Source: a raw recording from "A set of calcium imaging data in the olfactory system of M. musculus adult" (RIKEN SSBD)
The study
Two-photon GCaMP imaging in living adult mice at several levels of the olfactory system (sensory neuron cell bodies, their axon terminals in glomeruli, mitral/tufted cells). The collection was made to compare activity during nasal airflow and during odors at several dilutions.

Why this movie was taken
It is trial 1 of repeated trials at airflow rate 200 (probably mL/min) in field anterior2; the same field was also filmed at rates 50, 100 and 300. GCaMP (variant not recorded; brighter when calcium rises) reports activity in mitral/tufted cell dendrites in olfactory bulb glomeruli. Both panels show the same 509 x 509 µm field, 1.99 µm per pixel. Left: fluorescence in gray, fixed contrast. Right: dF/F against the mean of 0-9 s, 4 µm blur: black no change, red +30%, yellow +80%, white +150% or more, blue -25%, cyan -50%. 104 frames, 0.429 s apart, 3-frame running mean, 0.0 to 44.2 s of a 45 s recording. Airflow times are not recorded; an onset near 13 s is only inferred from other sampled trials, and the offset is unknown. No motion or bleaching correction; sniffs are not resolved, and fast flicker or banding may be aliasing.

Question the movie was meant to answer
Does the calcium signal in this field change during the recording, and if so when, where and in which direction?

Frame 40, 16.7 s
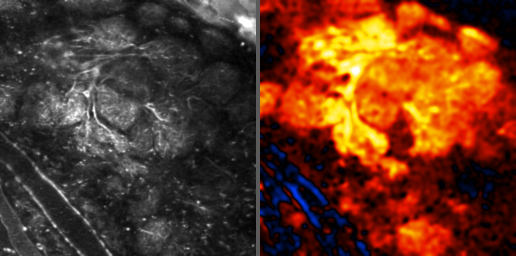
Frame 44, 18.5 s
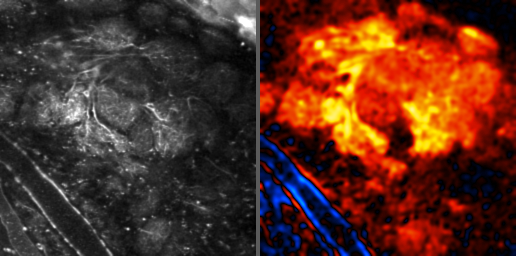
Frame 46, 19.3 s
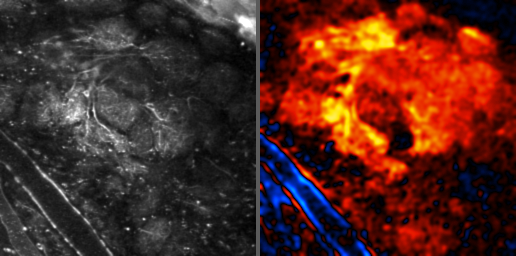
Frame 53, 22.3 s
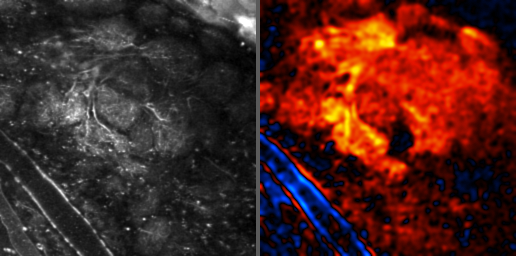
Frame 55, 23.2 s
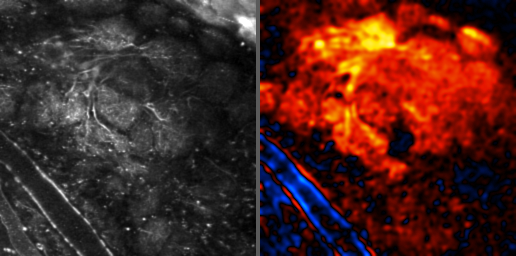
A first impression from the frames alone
A glomerulus unexcited or slightly suppressed during the main response becomes active only afterward. The notes describe the late gain of the far-side glomerulus but do not connect it with its earlier behavior. Its late outline (28.8-36.5 s) overlaps a patch that stays dark at the 15.0 s peak, while most neighbors are strongly active. That patch shows faint loss in many frames from 16.3 to 24.0 s, then gains weakly from about 28.8 s and is clearest near 30-35 s. Sign reversal in one place would fit dendrites inhibited during airflow and released or rebounding later. In other work, mitral/tufted cells can be suppressed by stimuli and respond at their end. Inhibition is inferred here. The early loss is shallow and could be focus, blood volume or neuropil subtraction by nearby tissue changes.

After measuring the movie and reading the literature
One barely responding glomerulus brightens after airflow
While most of this patch of mouse olfactory bulb lights up, apparently during nasal airflow, one glomerulus barely responds and then brightens by about 4-7% several seconds later in six of six recordings; it also dims by about 2-3% beforehand, but clearly in only four of the six, and nothing here proves that it was inhibited.

Most of this olfactory bulb field lights up near 13 s, when airflow seems to begin. One dim, round glomerulus about 80 um across barely joins in. Is it held down, then released?

What cannot be tested comes first: there is no calcium-insensitive channel, no trial without airflow, no sensory-terminal imaging of this field and no drug. Inhibition therefore remains an inference. The one prediction that could be checked, deeper loss with larger gain, went the other way (r=+0.78, n=6), with a bias from shared baseline noise.

The late brightening is solid. Outlined from three trials at the same rate, the patch gains 4-7% at 28.8-36.5 s in six of six trials, including the three held out, whichever baseline is used. Its weak response while neighbours are active also holds in all six: a few percent at onset, against about 20% in its surroundings.

The early loss is less secure. Its mean is negative in six of six (about -2%, t=-5.3), but only four lie clearly outside baseline wander. In the main movie the first frames are bright, and a later baseline cuts the loss from -1.2% to -0.5%, within noise; 200_3 also shows almost none. Immediately after the response the patch is below its ring in only four of six trials.

Could the loss be optical or vascular? Puncta lose 2-7% contrast in the same period, a nearby vessel darkens, and field-wide dimming would show best in a patch with no excitation to hide it. Against this, loss and gain share an outline (79%), and the loss is similar at rates 50 and 300 while the vessel dip differs nearly threefold, from one trial each. I put a real calcium decrease at about 45%.

Even a real loss need not cause the gain. A patch strongly excited early also gains late in six of six trials, and another dims after the response in six of six without a comparable gain. Loss is neither necessary nor sufficient. Late activity of the gaining patches looked synchronous, but not after detrending.

The nearest opened paper is PMC3578271: inhibited juxtaglomerular neurons, four of seven rebounding after odor offset. PMC11908152 reports suppressed mitral/tufted glomeruli beside excited ones during odors. What is left as new is one glomerulus in one field with a repeatable late gain after airflow. The record has no paper text, and the probable source paper could not be read.

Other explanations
1. The dip is optical or vascular and the late gain is real (about 45%). For: the vessel darkens 12-18% in the five 200/300 trials, recovering by about 30 s; puncta contrast falls; an unexcited patch would reveal field-wide dimming that neighbours hide. Against: 79% overlap with the late outline; does not scale across rates like the vessel dip (one trial each at 50 and 300).
2. The late gain is general post-airflow or spontaneous activity, not release from inhibition of this glomerulus (about 65%; compatible with a real dip). For: a patch at x=75, y=166, excited +32 to +42% early, also gains 5-11% at 28.8-36.5 s in 6 of 6; a patch at x=142, y=147 dims 2-8% at 24.5-26 s in 6 of 6 but averages only -2.9 to +0.5% late. Against: raw correlations between the two gaining patches (0.43-0.83) fall to -0.20 to +0.43 after detrending, higher than the ROI-control correlation in only 2 of 6, so they are not shown to fluctuate together.
3. Late calcium response timed from onset rather than offset (about 15%): not separable, since duration seems fixed; at rate 50 the ROI is still negative at about 23.6 s although the cluster ended by about 18 s.
4. Noise or processing. For the late gain <3% (6 of 6, also in gray neuropil, +8 to +15% display units); for the early loss in the main movie alone it cannot be excluded.
5. Lateral motion (<3%). Axial motion cannot be measured and belongs to rival 1.

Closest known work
Nearest opened: PMC3578271 (passages read; Homma 2013): mouse juxtaglomerular neurons with INHIBITED and OFF responses to odors; inhibited cells resume firing after offset and 4 of 7 rebound above the prestimulus rate. Same: decrease, then overshoot. Differs: single interneurons, odor not airflow, rapid recovery rather than a gain several seconds later, and inhibition verified by spikes.
PMC11908152 (passages read): mitral/tufted glomeruli in awake mice; suppression of some grows with excitation of others; interglomerular inhibition modelled. Differs: odor; no late gain in the passages read.
PMC13116878 (passages read): basal glomerular activity is glomerulus-specific and partly airflow-driven; summarises Iwata 2017 as airflow-responsive mitral dendrites projecting to about 80% of glomeruli, so non-responders are expected. Differs: no suppression then late gain in the passages read.
PMC6367436 (abstract only): sparse lateral inhibition from unorganized surrounding glomeruli.
Left as new: only the repeatable late gain of one barely driven glomerulus after airflow without added odor.

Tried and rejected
Fine-scale anticorrelation of early and late maps (cross-trial rho about -0.66 around the glomerulus) was rejected: 11% of distant disks were equal or stronger.
Co-fluctuation of the late-gaining patches was rejected after detrending.
Early loss predicting late gain: wrong sign.
Left panel alone: unknown offset and display floor make fractional values in dim tissue unreliable; decoded dF/F is primary.
PROCESSING: the right panel divides by the 0-9 s mean, so bright first frames push later values down; this creates over half of the main movie's apparent loss. The 3-frame mean blurs timing by about 0.4 s and the 4 um blur cannot make an 80 um patch. Still frames exaggerate sign changes because the map switches from blue to red at zero. Single plane, no projection; out-of-plane light is not separable.
Rate 100 was not examined; rates 50 and 300 had one trial each.

